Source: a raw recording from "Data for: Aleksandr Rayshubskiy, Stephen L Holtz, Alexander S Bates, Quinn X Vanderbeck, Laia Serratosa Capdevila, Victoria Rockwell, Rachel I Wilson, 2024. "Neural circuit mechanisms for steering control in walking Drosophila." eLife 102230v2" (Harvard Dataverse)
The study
The authors investigate how neural circuits control steering in walking Drosophila. This deposit holds 177 volumetric two-photon trials of the central complex, from four experimental and four control flies. From file labels, pump puffs (presumably ATP) were meant to activate P-EN1 neurons through the channel P2X2.

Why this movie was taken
It is one control trial of many. The inferred genotype has GCaMP6f in E-PG compass neurons and a P2X2 transgene without a P-EN1 driver. No puff is logged, so puff times are unknown. The fly is inferred to be tethered on a ball; walking is not shown. Top: green is channel 1 (inferred GCaMP6f), magenta the red detector (source unknown). Bottom: green dF/F of the same field, black-red-yellow-white for 0 to 1.6, relative to each pixel's 20th percentile. There are 250 frames, 0.2421 s each, covering 60.5 s. Each averages 3 volumes of 16 planes (nominal step 6 µm), so depths overlap. Images are smoothed, without motion correction, so brain movement can change dF/F; mottling in dim areas may be noise. The neuropil is not named; orientation and scale are unknown.

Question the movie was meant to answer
In a control fly, does the green signal change over the minute, and if so where and when?

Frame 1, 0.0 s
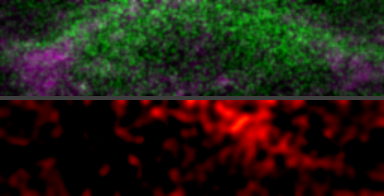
The E-PG neurons, presumably the cells carrying GCaMP6f here, are the fly's compass. In other work, each E-PG links one wedge of the ellipsoid body to one glomerulus of the protocerebral bridge. Recurrent excitation and broad inhibition hold their activity in a single ellipsoid-body bump, seen as one peak in each half of the bridge, that tracks heading. P-EN neurons return bridge activity to the ellipsoid body with an offset, so when the fly turns, the more active side pushes the bump around [PMC5440168]. Activating P-EN1 cells through ATP-gated P2X2 should therefore displace the compass and reveal whether steering corrects it. This control apparently lacks the P-EN1 driver, so any bump movement should come from the fly's own behaviour or from leaky or nonspecific effects of a puff.

The GCaMP-bearing neurites form a broad arch around a darker centre, with thin neurites leaving on both sides. That fits the donut-shaped ellipsoid body cut by the field edge better than the bar-shaped bridge, though the neuropil is unnamed. Calcium is unevenly distributed along it: one patch, just to one side of the arch's middle, stands moderately above its own baseline, with a weaker extension down that flank, while the opposite flank is mostly near baseline. This is probably a local group of active E-PG arbors, but a single frame cannot separate a compass bump from brain movement, and the scattered faint specks may be noise.

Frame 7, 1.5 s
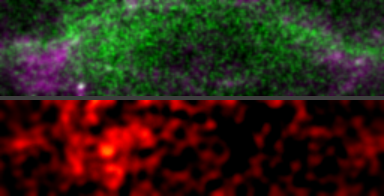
The compass activity swept from one flank of the arch, over its crest, to the opposite flank in about 1.5 s, roughly 100° per second if the arch is part of a ring. GCaMP signal concentrated at the crest by 0.5 s, peaked there near 0.7 s, then faded as the far flank rose; the flank that was active first is now near baseline. This orderly handover suggests that successive E-PG wedges were recruited while those left behind were silenced, as when P-EN input pushes the bump during a turn. A spontaneous turn is the likeliest cause, but walking and puff times are unknown, so a nonspecific puff effect remains possible.

A single travelling patch, without a partner in the other half, fits part of the ellipsoid-body ring; in the bridge the same activity would form two peaks [PMC5440168]. The brain did move slightly in the first second, when thin rims along both flanks brightened together at 0.2–0.5 s, and the crest meets the field edge, so its peak may be distorted. The shift is tiny compared with the distance the patch travelled, so movement cannot explain the side-to-side transfer.

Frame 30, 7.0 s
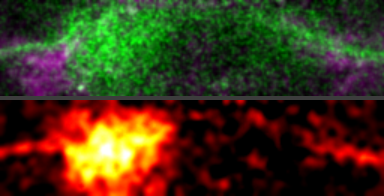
The E-PG population now holds its activity on one flank while changing its strength. After the sweep, calcium stays on the flank it had just reached: it climbs to a strong peak by 3.4 s, leans toward the crest at about 4–4.6 s, weakens and settles lower on the flank at 5.1–6.1 s, and is strong again by 7.0 s. The opposite flank remains near baseline throughout. This persistence fits a ring attractor, in which recurrent excitation sustains the active wedges while broad inhibition silences the rest, so the represented heading probably wandered by only a few tens of degrees. In other work, bump amplitude rises with rotational speed [PMC9729112], so the strength changes could reflect bouts of movement, which cannot be checked here.

The thin neurites beyond both flanks brighten and dim with the bump, while the second detector's signal from neighbouring tissue stays steady. They therefore probably carry calcium of the same E-PG cells, whose axons leave the ellipsoid body for the bridge and gall [PMC5440168], rather than marking a shift of focus. No large, lasting displacement suggests a puff effect.

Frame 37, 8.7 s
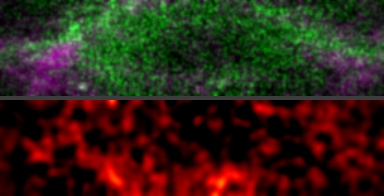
The E-PG bump is leaving the flank it had held and sliding along the arch's underside. The active flank weakens unevenly from 7.0 s, with a partial rebound at 8.0 s and its centre wavering by only a few tens of degrees. Then from 8.3 s calcium concentrates at the flank's lower edge, and by 8.7 s it spans the underside on both sides of the arch's middle while the original flank is close to background. GCaMP6f usually decays within a few hundred milliseconds, so the slow first phase probably reflects declining firing, whereas the last half-second is a handover to neighbouring wedges.

If this is part of the ellipsoid-body ring, the bump is rotating onto an arc at or beyond the field edge, in the same sense as the first sweep. That arc is cut off by the field, which would make the bump look weaker than it is.

The thin neurites beyond the flanks dim as the bump leaves, but the tissue itself does not shift measurably and the second detector's signal is steady, so a focus change is unlikely to explain the loss.

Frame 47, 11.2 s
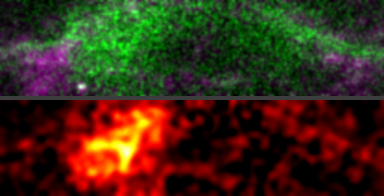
The E-PG bump travels around the lower part of a ring and then reappears on the flank that held it before. Calcium at the arch's underside at 8.7 s extends onto the opposite flank by 9.2 s and centres there by about 10.0 s, an order that supports an ellipsoid-body ring.

At 10.2 s both flanks are weakly active together, and by 10.4 s the flank beside the small bright spot is active and the other is near baseline. The crest stays low in every intervening frame. The bump either crossed the crest very fast, at well over 300° per second, in the direction of the first sweep, or jumped: one group of wedges faded while the opposite group grew. It then stays on this flank and strengthens, especially by 11.2 s, as recurrent excitation would allow; averaging volumes may have diluted it while moving.

Movement alone poorly explains this alternation. A fast turn by the fly is likely, but a puff effect cannot be excluded.

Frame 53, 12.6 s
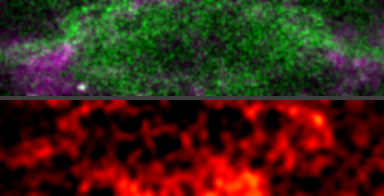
The E-PG bump surges, then leaves its flank along the arch's underside, the same route it took at 8.3–10.0 s. Calcium jumps to the top of the dF/F scale at 11.4–11.7 s, and the active patch is already sliding from the crest side toward the lower flank. It reaches the lower margin by 12.1 s. By 12.6 s the strongest remaining signal lies under the arch, just past its middle, and the original flank is near baseline.

This repeated, orderly path strengthens the ring interpretation. Successive wedges are probably being recruited by P-EN input during another turn in the same direction, and the surge just before may reflect the fly starting to move. The weaker bump below may be cut off by the field edge or blurred by volume averaging.

The brain shifts slightly sideways during the surge, by far less than the bump's travel, which would fit movement of the fly but cannot carry the patch around the arch. The thin neurites on both sides brighten and fade with the surge without a matching change in the second detector, so they probably share the same E-PG calcium. A puff effect remains untestable.

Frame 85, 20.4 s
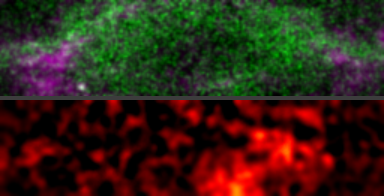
The E-PG bump becomes weak and unsettled and then changes sides repeatedly, so the compass is probably being driven through large heading changes. From 12.6 to about 14.3 s calcium hovers under the arch, now before and now past its middle, without a clear peak on the far flank. It then slips back to the lower part of the flank beside the small bright spot by 14.6–15.8 s, a brief backtrack. At 16.0 s it switches within a frame to the underside past the middle and the far flank, centring there at 16.3–16.8 s. By 17.7 s it is back near the spot, through a faint stage with no visible crest peak. From 19.7 to 20.4 s it drops to the lower flank and out along the underside to the far flank.

One side is strong while the other is quiet for most of this, as broad inhibition would enforce. The two clear departures, at 16.0 and 20.2 s, take the underside like the earlier exits, whereas the return near 17.3 s could be a continued turn or a jump.

The bump is much weaker than during its earlier holds, perhaps because it was moving while the volumes were averaged. The edge under the arch brightens with the bump while the second detector does not, so it probably reports calcium. A puff effect remains untestable.

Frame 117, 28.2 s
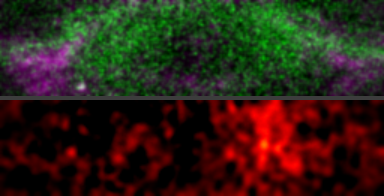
The E-PG population passes through a weak phase, then regains a clear bump on the flank far from the small bright spot. Far-flank calcium declines gradually and is low by 21.6 s, and at 22.5–23.1 s signal is low and scattered, with no convincing single peak. A modest patch then sits low beside the bright spot and along the underside at 23.3–24.8 s. At 25.0 s that patch and a new far-flank patch are present together; by 25.3 s only the far one remains, and it surges to a strong peak reaching toward the crest at 25.5–25.8 s. It fades by 26.5–26.7 s, recovers to about half the peak at 27.4–27.7 s, and is declining again at 28.2 s.

The weak phase could reflect reduced drive while the fly was still, or a bump smeared by averaging. The handover at 25.0 s, with both sites briefly active and little signal on the crest or underside between them, resembles a jump in which one group of wedges suppresses another more than a steady sweep. The later dips look like changes in gain at one heading, because the near flank stays at baseline throughout and no full turn appears.

The bright spot stays in place, making brain movement an unlikely sole cause. A puff effect remains untestable.

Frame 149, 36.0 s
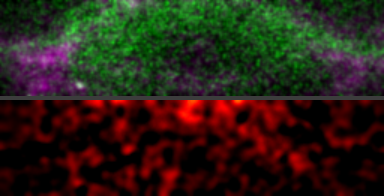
The E-PG population now keeps its bump on the far flank for several seconds while its strength swings widely, then that flank falls quiet. Calcium there is strong at 28.8–29.4 s, weak but still centred there at 30.9 and 32.1 s, at the top of the dF/F scale at 33.3 s, and moderate at 34.7 s. The near flank stays close to baseline throughout, so the bump did not circle the ring. The compass was probably holding a similar heading through recurrent excitation, with its gain perhaps rising during bouts of movement. Within this hold the bump leans a few tens of degrees toward the crest as it weakens and swings back when it surges, so the heading may have wandered a little.

By 36.0 s the far flank is near baseline, and only weak, patchy calcium lies at the crest. The bump may be starting over the crest as in the first sweep, or it may simply be weak; the field edge leaves this uncertain.

The bright spot barely shifts and the near flank stays quiet during the surge, so movement is unlikely to be the main cause. A puff effect remains untestable.

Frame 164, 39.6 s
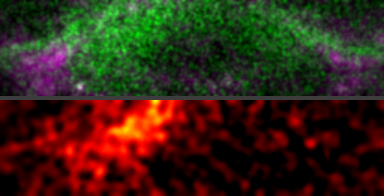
The E-PG bump lingers between the far flank and the crest, then reverses along the underside and re-forms strongly on the flank beside the small bright spot. Calcium rises from the far flank's shoulder to the crest at 36.4 s, fades along that flank by 37.2 s, is weak at 37.9 s, and briefly brightens again at the crest and far flank at 38.1 s.

The centre then drops to the underside just past the middle at 38.4–38.9 s, appears at both ends of the underside at 38.9 s, lies weakly on the near flank at 39.1–39.4 s, and reaches that flank's crest side at 39.6 s. This is opposite in direction to the earlier sweeps, about 260° in 1.5 s if the arch is a ring, and the crest stays quiet in between. P-EN input from the other side of the bridge would drive such a reversal when the fly turns the other way. The 39.6 s position toward the crest fits the same reversed travel carrying past the lower flank, though the bump is faint at 39.1 s and a jump across that gap is possible.

The brain shifts slightly sideways near 38.6 s, by far less than the bump's travel, which favours real calcium redistribution. A puff effect remains untestable.

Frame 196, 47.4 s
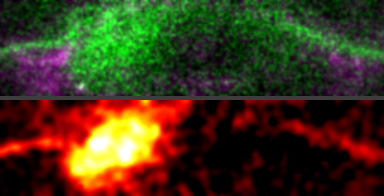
The E-PG compass now settles on the flank beside the small bright spot and holds that position through deep changes in strength. Calcium is strong there from 40.2 to 43.5 s, drifting slightly from the crest side toward the lower flank and then back, with its maximum near 42.9 s. It collapses to scattered, weak signal at 44.5–45.2 s, re-forms at the same site by 45.4 s, and reaches the top of the dF/F scale at 47.4 s. The opposite flank's broad arbors stay near baseline throughout. During the faint second, what signal remains is mostly on the same side, and no peak passes along the underside or the far flank. The heading was therefore probably retained, perhaps by weak residual firing that recurrent excitation re-amplified.

The thin neurites beyond both flanks are bright when the bump is strong and dim when it is weak, although the brain barely shifts and the second detector's signal stays steady. They probably carry calcium of the same E-PG cells, which makes the collapse and recovery a real change in activity rather than a loss of focus. In other work bump amplitude rises with rotational speed [PMC9729112], so the swings could follow the fly's movement. A puff effect remains untestable.

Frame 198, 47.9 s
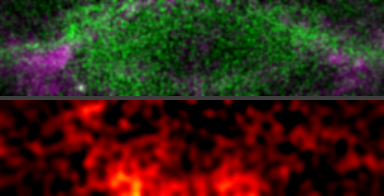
The E-PG bump abruptly leaves the flank it had held and moves onto the arch's underside, so the compass is probably being driven through another fast turn. Calcium falls from the top of the dF/F scale to a moderate level by 47.6 s, with the active patch already shifted toward the lower flank. By 47.9 s that flank is weak, and modest signal spans the underside from below it to just past the middle. This repeats the exit route of 8.3–8.7 s and 11.4–12.6 s, but takes only about half a second. The loss, roughly half per quarter-second, is near GCaMP6f's decay limit, so the abandoned wedges were probably silenced quickly, as inhibition from newly recruited neighbours would do.

The two underside patches may be one moving bump smeared by volume averaging. The thin neurites beyond the flanks fade as the bump leaves, while the second detector's signal holds steady, so a focus shift is an unlikely cause of the drop. Arrival on the far flank would confirm the turn.

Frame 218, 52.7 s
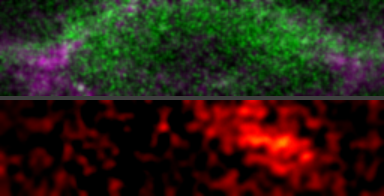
The E-PG bump arrives on the far flank, confirming the exit I flagged at 47.9 s, and then alternates once more between the flanks in steps. Calcium lingers under the arch just past its middle at 48.1–48.8 s, moves up the far flank by 49.3–49.6 s, and by 50.1 s lies weakly on the flank beside the small bright spot. It stays there about a second, clearest at 51.0 s, then fades into scattered signal at 51.5 s. By 51.8–52.0 s it spans the underside and far flank, and by 52.7 s it is strengthening and spreading toward the crest.

The two far-flank arrivals are about 2.4 s apart, but the bump did not advance steadily: it paused on each flank and changed sides within a quarter to half a second. No crest peak appears at 49.6–50.1 s, so the first change may be a very fast crossing or a jump; the second passes at least partly along the underside, in the usual direction. P-EN input during bursts of turning would produce such steps.

A thin arc at the far shoulder lights up when the underside is active, without a matching change in the second detector, so it is probably a neurite of the same E-PG cells; the bright spot stays put. A puff effect remains untestable.

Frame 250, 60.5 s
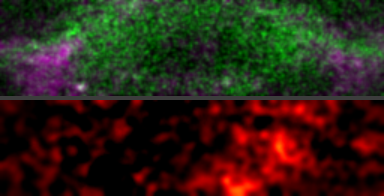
The E-PG bump stops on the far flank, so the heading changes of the previous seconds probably paused there. Calcium reaches the top of the dF/F scale at 53.9 s and stays strong, leaning toward the crest, until 55.4 s. By 56.4–57.1 s no single peak stands out: weak signal lies on both flanks and the crest, and at 57.8 s it remains weak and scattered. The far flank regains strength from 58.6 s and is strong again at 59.3–59.5 s. Nothing passes along the underside in this gap, so the bump more likely lost gain, perhaps drifting toward the crest and back, than circled the ring.

The brain does move at 59.3 s, when the rims shift and sharpen, so that frame's shape is less reliable. Over the last second, however, far-flank calcium falls while the underside just past the middle rises in every frame to 60.5 s, a slide opposite to the usual direction that probably marks a reversed turn.

Over the minute, the green signal mainly alternates between flanks, via the crest or underside or by abrupt switches, with pauses. That fits a working compass following the fly's own turns; without puff times, a nonspecific puff effect cannot be excluded.

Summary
E-PG neurons, the likely GCaMP6f carriers, form the fly's compass. In other work, recurrent excitation and broad inhibition hold one activity bump in the ellipsoid body, and P-EN input moves it as the fly turns [PMC5440168]. Here calcium behaved like such a bump on an arch that is probably part of that ring. It crossed from the far flank over the crest to the flank beside the small bright spot by 1.5 s and stayed there until about 8 s. It then left along the underside, reached the far flank at 10.0 s and was back by 10.4 s. A second underside exit at 11.4–12.6 s began several seconds of weak, repeated side changes. The bump mostly held the far flank at 25.5–36 s, reversed along the underside near 38.4–39.4 s, then held the near flank at 39.6–47.4 s, with large swings in strength. It left again at 47.6–47.9 s, alternated once more in abrupt steps, and was strong on the far flank at 53.9–55.4 and 59.3 s. Turning is the likely cause, but walking was not shown.

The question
The green signal clearly changes during the minute, so the movie answers when and where, though anatomical location only partly. Activity is modest near the crest on the far flank at 0.0 s, on the underside at 8.7 s, on the far flank at 28.2 s, very strong on the near flank at 47.4 s, and weak on the far flank and underside at 60.5 s. The flanks alternate while the second detector's signal stays steady and the brain shifts only slightly, mainly in the first second and near 11.5, 38.6 and 59.3 s, so most of the change is real calcium redistribution. Similar wandering bumps appear in two other trials of this fly without a logged puff. In one trial of a fly with P2X2 in P-EN1 cells, each of three puffs was followed by a strong response at one stereotyped site; nothing here repeats in that way. Without puff times, however, the movie cannot show whether this control ignores the puff, and several abrupt side changes are too fast to tell a sweep from a jump.

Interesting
First, the bump nearly vanished at 44.5–45.2 s, then re-formed at the same site by 45.4 s and peaked at 47.4 s, with no visible excursion between. Weak residual firing or synaptic input may preserve heading. Confidence is moderate, because a faint bump is close to noise. Motion-corrected imaging with a stable red reference, with the fly in darkness, would test this.

Second, departures from the near flank at 8.3, 11.9, 16.0, 20.2 and 47.6 s all took the underside, suggesting one preferred turning direction. Confidence is moderate for the route and low for a bias, since the bump ran the other way near 38.5 s and after 59.5 s. Ball tracking across many trials and flies would test this.

Third, thin neurites beyond both flanks brightened whenever the near-flank bump was strong, but much less with the far-flank bump. They may be E-PG axons carrying the same calcium toward the bridge or gall. Confidence is moderate that this is calcium rather than focus, because the second detector did not follow and the same pattern recurs in two other trials of this fly, but low for which axons they are. Tracing the neurites in a high-resolution stack, then imaging them together with the ring, would test this.

